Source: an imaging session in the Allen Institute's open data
# A still grating that will not hold still: visual cortex as a novice mouse stirs

A pattern of vertical stripes stands motionless on a screen, and one set of neurons in a mouse's primary visual cortex is active. Two seconds later they fall quiet and a different set takes over. Four seconds after that, the first set returns. The screen has not changed.

These swaps are the most surprising thing in this recording. The mouse spent more than half of its training period sitting still, with slow waves running through this patch of cortex, and during that time the neurons reported the screen almost without error. Then the waves stopped and the animal grew restless. Its cortex still signalled which way the stripes were oriented, but no longer signalled reliably where the vertical ones lay on the screen. The likeliest reason is that the eyes had begun to move, and that these neurons are tied very tightly to the image on the retina.

## The circuit and the experiment

Primary visual cortex receives signals from the retina by way of the thalamus, mainly in layer 4, which passes them to the layers above and below. In the textbook account, "simple" cells respond to an edge of one orientation with its light and dark sides in particular places. "Complex" cells pool such inputs, keeping the orientation and discarding the exact position.

This session, from the Allen Institute, followed 3,533 neurons in a 19-week-old female mouse. They lay in eight planes, 40 to 320 µm deep, in a column 400 µm wide. Excitatory and inhibitory neurons alike carried the calcium indicator jGCaMP8s, concentrated in the cell body, and they cannot be told apart here. Activity is given as a percentage change in fluorescence.

The head-fixed mouse was at the first stage of learning to report visual changes. For 15 minutes a stationary grating filled the screen and turned by 90° about every seven seconds, 121 times in all. Each turn brought a free drop of water (the protocol is described by Garrett et al., 2020, eLife). Five minutes of grey screen came before and after, followed by ten showings of a 30-second film.

There were four gratings: two vertical and two horizontal, going by the usual convention for their angles. The two of each pair, called twins here, are half a turn apart, which should exchange the light and dark stripes. The mouse showed no sign of learning. The lick sensor registered contact within a second of only 15 changes, and of just two of the last 40. This is a cortex viewing patterns that do not yet guide behaviour.

## 1. Stripe position matters as much as orientation, most of all at one depth

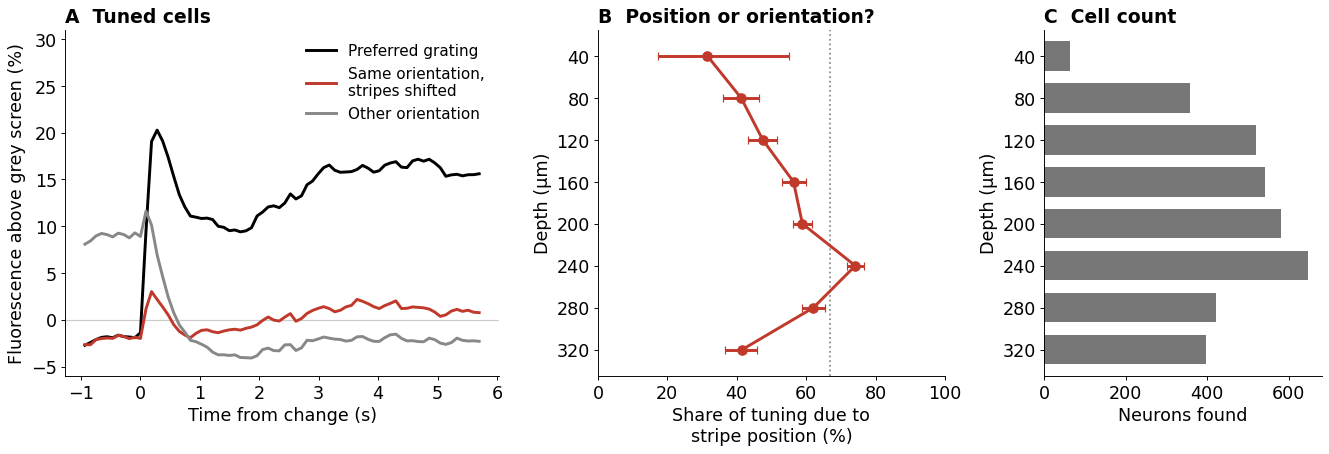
Three to six seconds after a change, 78% of neurons distinguished among the four gratings. Preferences were spread about evenly over the four, and neighbouring cells were scarcely more alike than distant ones.

Most strongly tuned cells preferred one grating and largely ignored its twin (panel A). On presentations separate from those that established the preference, about 1,250 such cells stood 16% above their grey-screen level for the preferred grating. They stood only 1% above it for the twin, and 2% below it for the other orientation. Only about one in five responded to the twin at least half as strongly as to its favourite, as a complex cell should, though two stripe positions make only a rough test.

The balance changed in an orderly way with depth (panel B, with 95% intervals across cells). Stripe position accounted for 41% of the grating-related variation in activity at 80 µm. Its share climbed to 74% at 240 µm, then fell back to 42% at 320 µm. The dotted line marks the value expected if every cell answered exactly one grating. The peak lies beyond it, as it would if cells excited by one grating were pushed below their usual level by its twin. The peak appeared for both orientations separately, and survived removal of the glow from surrounding tissue.

The 240 µm plane also held the most neurons (panel C). Its cell bodies were about 10 µm across, like those in the three planes above it, against nearly 13 µm in the deepest plane. A reasonable guess is that it samples layer 4, and that tolerance of position grows as signals are pooled above and below it. Electrode recordings in mice also find complex-like responses more often in layer 5 (Niell and Stryker, 2008, Journal of Neuroscience). However, 240 µm is shallow for layer 4, as is 320 µm for layer 5, and no anatomy confirms the assignment.

## 2. Slow waves sweep the column but leave the picture readable

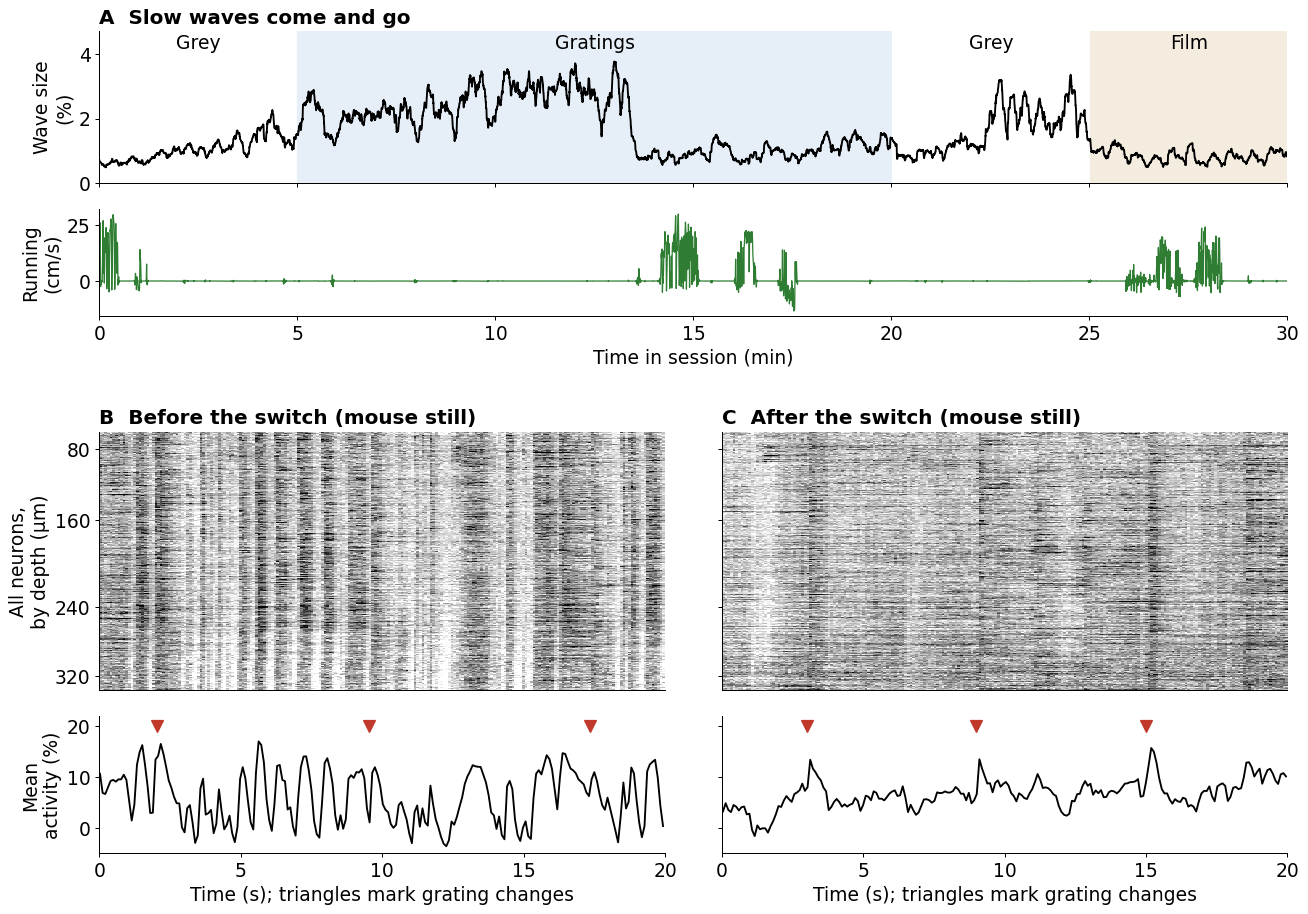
For the first eight and a half minutes of gratings, the running wheel was still for 99% of the time, and the neurons rose and fell together. The waves were irregular, with troughs typically 0.75 seconds apart. They reached every depth nearly at once. At least 86% of cells followed them, even with the signal of the surrounding tissue fully subtracted. Repeated changes on the screen and drops of water did not stop them.

Then, within a few seconds, the waves collapsed. A single lick contact and a faint twitch of the wheel came as they began to fade, but the first clear movement followed about 8 seconds after the collapse, and running after 45 seconds. Comparing only moments of stillness, wave size (the fluctuation of mean activity at one to three cycles per second) fell from 2.6% to 1.1%. The average correlation between two neurons at those frequencies fell from 0.078 to 0.017. Mean activity hardly moved, from 5.6% to 5.8%. The neurons were about as active as before, but far less in step. The waves came back on the grey screen, about five minutes after running had ended, so they did not need the gratings.

The waves cost the cortex surprisingly little. Tuned cells stayed active in the troughs, where their lead over cells of the other orientation was about 60% of its size at the crests. A tenth of a second of activity in 100 randomly chosen neurons gave the correct orientation 94% of the time during the waves, and 95% afterwards. The whole population was 99% correct even in the troughs.

Such synchrony is typical of drowsy or quietly resting cortex. Changes of waking state are known to track acetylcholine and noradrenaline inputs (Reimer et al., 2016, Nature Communications), and a rise in these, not measured here, may have ended the waves. Whether the mouse was ever asleep is unknown. In monkeys, synchrony degrades visual coding (Beaman et al., 2017, Nature Communications). It probably did little harm here because the distinction was a coarse one, and because a wave shared by nearly all cells shrinks the differences between them without reversing them.

## 3. In the restless mouse, vertical-stripe populations swap places

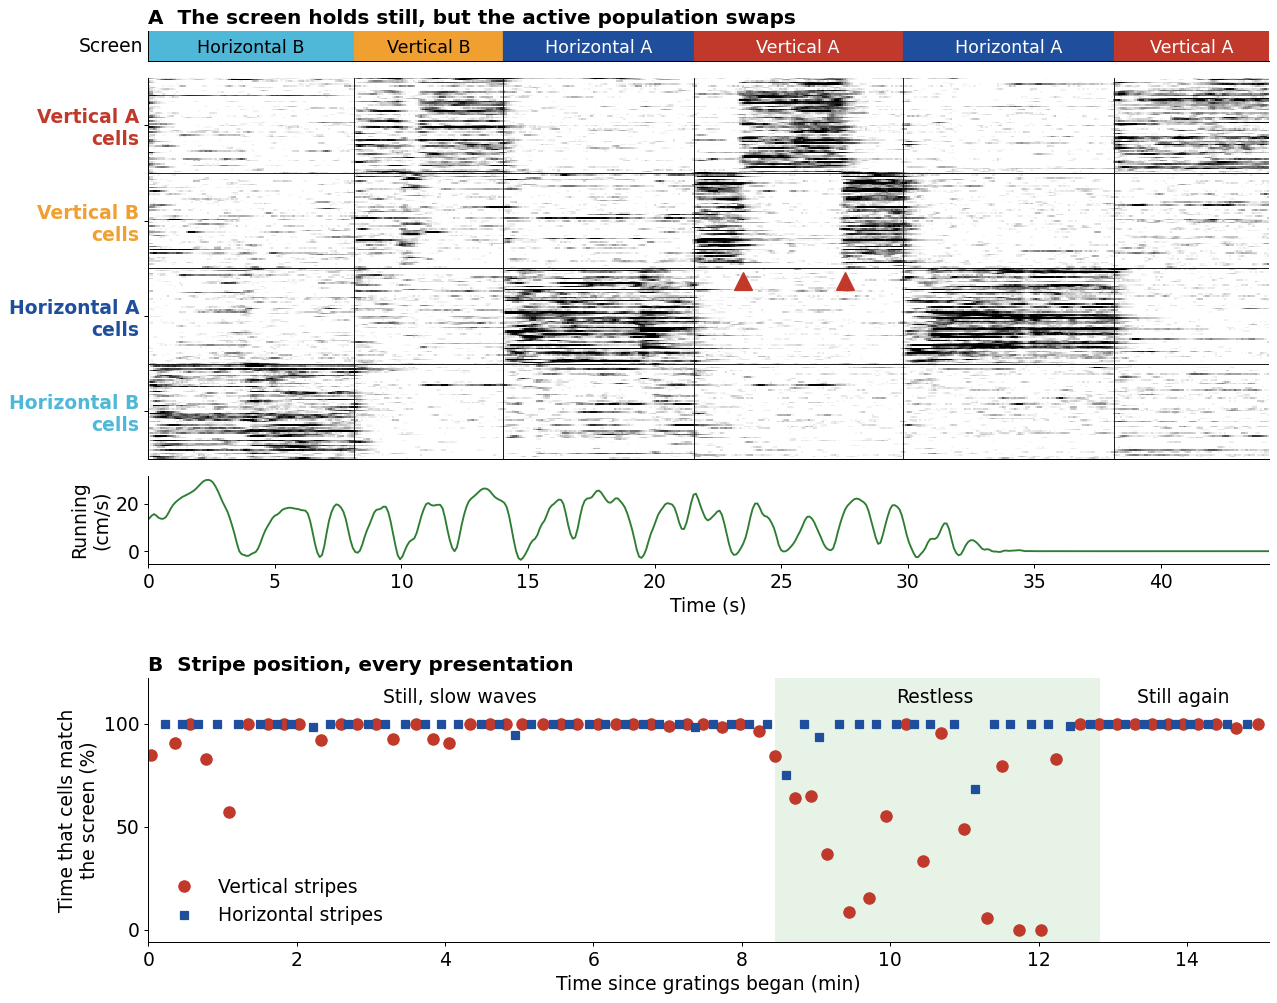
After the waves ended came a restless spell of about four and a half minutes, nearly half of it spent moving. Panel A shows 44 seconds of it, for the 60 cells that had been most selective for each grating during the earlier stillness. Darker means more active. At the arrowheads, in one of the clearest examples, the two vertical populations trade places under an unchanging screen.

Before the spell, the population signalled the wrong vertical twin 4% of the time. During it, the figure was 46%, close to a coin toss. Once the mouse settled, it fell below 1% (panel B). Horizontal stripes were largely spared, with the wrong twin signalled only 4% of the time during the same spell. Orientation itself was never mistaken in that period, once a grating had been up for a second.

The position signal was as strong as before, but often pointed the wrong way. It reversed fully 17 times, in 10 of the 17 vertical presentations, typically within half a second. It reversed three times in the 17 horizontal presentations. The other 87 presentations held just one reversal, which coincided with a brief movement of the wheel.

Several dull explanations fail. The upper and lower halves of the column wandered together, with a correlation of 0.95. Movement of the brain under the microscope should disturb the vertical populations whatever is on the screen, yet their balance varied only a sixth as much under horizontal stripes. Slow drift would not undo itself when the mouse settled. Running was not required either, since the vertical signal was wrong 39% of the time during the pauses between bouts. Each of the 17 reversals did, however, come with some movement of the wheel, if only a faint twitch.

Sideways eye movements would explain the pattern. A sideways shift slides horizontal stripes along themselves and changes nothing, but it can put a dark vertical stripe where a light one was. Head-fixed mice make mainly horizontal eye jumps, averaging about 12°, when they try to turn their heads (Meyer et al., 2020, Current Biology). In the published protocol, one stripe is 12.5° wide. A typical jump is therefore just the size needed to turn a grating into its twin.

This remains an inference, because no record of eye position was available, although one further observation, described in finding 5, agrees with it. If it is right, the neurons were never wrong. They were reporting the retina, with little correction for where the eye was pointing.

## 4. Some cells announce a change and others take seconds to join

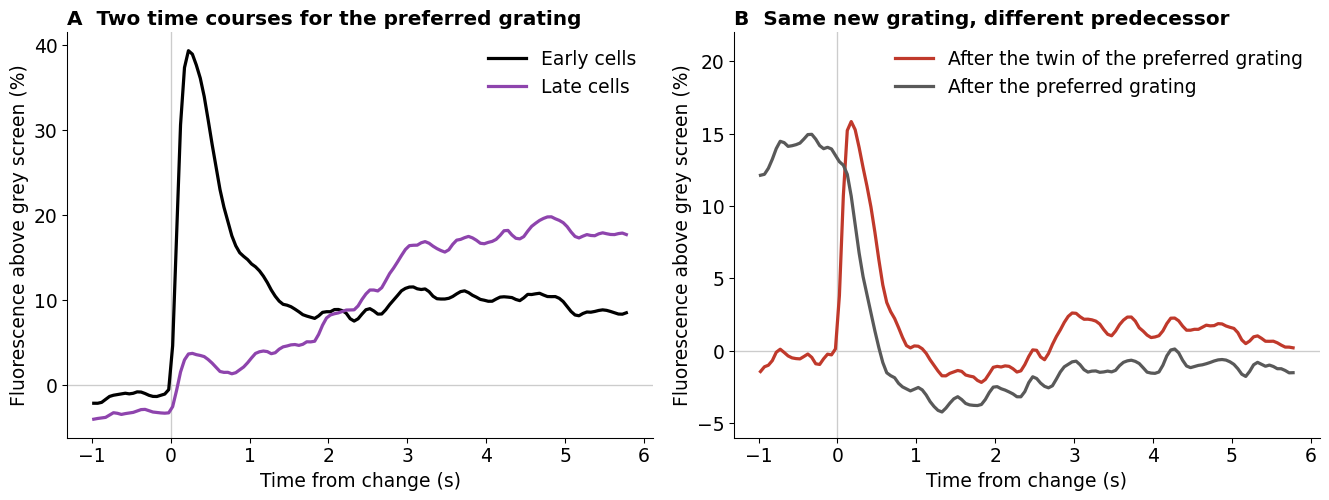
Each change set off a burst that began within 80 milliseconds and peaked within 200. A lull followed. During the slow-wave period, mean activity went from 6.5% to 12.3%, sank to 2.8% in the following one to two seconds, and recovered by about three seconds. After the waves ended the burst was the same size. The lull was about two-thirds as deep while the mouse was still, and under a third as deep while it moved.

One might expect the response to a motionless pattern to die away from there. Instead, tuned cells were about as bright at eight seconds (14% above grey) as in the first half second (16%). Fluorescence blunts the opening burst, and the rise in firing inferred from it settled at about 40% of its value in that first half second. In half-second windows, 53% of neurons distinguished the gratings at the start, 39% in the lull and 58% at five seconds.

The active cells were partly different ones, however (panel A). A quarter of strongly tuned cells were early, responding at least twice as much at the start as later. On separate presentations they fell from 31% to 10%. A third were late by the opposite criterion. They rose from 2% to 18% and took two seconds to get halfway. These are the two ends of a continuum. The early and late patterns of preference each repeated well between separate sets of trials, with correlations of about 0.8. They correlated at about 0.5 with each other, once the fading glow left by the previous grating was discounted.

A sluggish indicator is not the whole explanation, because late cells lost half their signal within 0.3 seconds when their grating left. Yet their inferred firing rose by only about a third, so calcium build-up may exaggerate the climb. One possible mechanism is that the burst recruits broad inhibition, whose slow decline releases cells with a weaker but steady input. The lull did not need licking. But water came with every change, so a contribution from its delivery cannot be excluded.

## 5. The departed grating leaves a negative image

Each grating could follow either twin of the other orientation, so the same picture arrived with two different histories. In 20% of neurons, the first half second of the response depended on which twin had just gone.

The effect was the reverse of a lingering trace. It was plain in some 700 cells whose opening burst favoured one grating over its twin (panel B of the figure above). Quiet under the twin, they burst to an average of 12% when it was replaced, although the new stripes were at right angles to the ones they preferred. When the same new stripes followed their preferred grating, they averaged only 5% and were falling.

Across the population, the cortex briefly behaved as though it were seeing the new grating plus a photographic negative of the old one, at about a third of the strength of a real grating. The negative appeared on 65 of the 68 changes during the slow-wave period, and horizontal stripes still left a weaker one after the waves had ended. A faint version remained five seconds later, at 13% of the sustained response to a real grating. By then it could be detected in the population but in fewer than 1% of single cells. The identity of the next grating, a control for chance, had no such effect.

The opening burst has a simple possible source. A patch of retina under a dark stripe can only stay dark or brighten at the change, so any cell sensitive to changes in light receives the new image minus the old, and a simple cell would read part of that as the opposite grating. The remnant seconds later points to slower adaptation, as in a negative afterimage. Retinal rebound is a leading account of human afterimages, though cortex may contribute too (Dong et al., 2017, Scientific Reports). Fatigue of the previously active cortical cells could also produce part of the difference seen here.

If the swaps in finding 3 come from eye movements, the negative image should follow whichever vertical population was last active, whatever was on the screen. Over the 17 changes available it did, with a correlation of −0.8 in inferred firing. The fading glow of recently active cells masks this in overall fluorescence, but cells with little sustained response showed it directly, at about −0.6. The twin actually on the screen had no detectable effect. This fits a shift of the retinal image, without proving one.

## 6. Preferences hold steady while running changes the gain

Apart from the swaps, the cells kept their identities. Of 1,115 neurons strongly tuned in the first 34 presentations, 70% had the same favourite among the four gratings in the next 34, and 73% in the final 19. Chance would give 25%. The preferred orientation was kept by 87% and 85%. Agreement thus did not decay over the quarter of an hour, despite the change of brain state, which suggests that most disagreement is trial-to-trial variation. In the restless spell, 86% of horizontal-preferring cells kept their favourite, against 57% of vertical-preferring cells.

Running had its own effect, beyond the loss of the waves. Comparing 16 running presentations with 37 still ones after the switch, mean activity rose from 5.7% to 7.6%, and the difference between preferred and non-preferred orientations grew by about a fifth. Cells differed: 20% were reliably more active and 10% less, where chance would give 2 to 3% each. Excited cells outnumbered suppressed ones in nearly every plane, by 35% to 8% at 320 µm. Only at 80 µm were the two groups equal, at 20% each.

A cell's response to running carried over to the film, with a correlation of 0.52 across cells, and to the grey screen, at 0.45. It therefore seems to belong partly to the cell, perhaps through its sensitivity to arousal signals or its share of local inhibition. These figures rest on only three bouts of running during the gratings, and small shifts of focus could contribute. The film drove repeatable activity in 98% of neurons, including 95% of those indifferent to the gratings, so those cells were not blind to the screen.

## What this column does

In this one untrained mouse, the upper part of visual cortex kept a continuous, position-specific account of a motionless image for as long as it was shown. That account was most literal in one densely populated plane and more tolerant of position above and below. It passed partly from early cells to late ones, and it carried a negative of the previous image. Large changes in brain state barely affected how well orientation could be read from it.

The task the mouse has yet to learn depends on noticing when the screen changes. The swaps suggest a difficulty: a movement of the animal's own eyes may replace the active population almost as thoroughly as a real change does. Cells that respond to both twins, more common in the shallowest and deepest planes, would be a useful source for telling the two apart. Whether learning comes to rely on them is a question for later sessions.

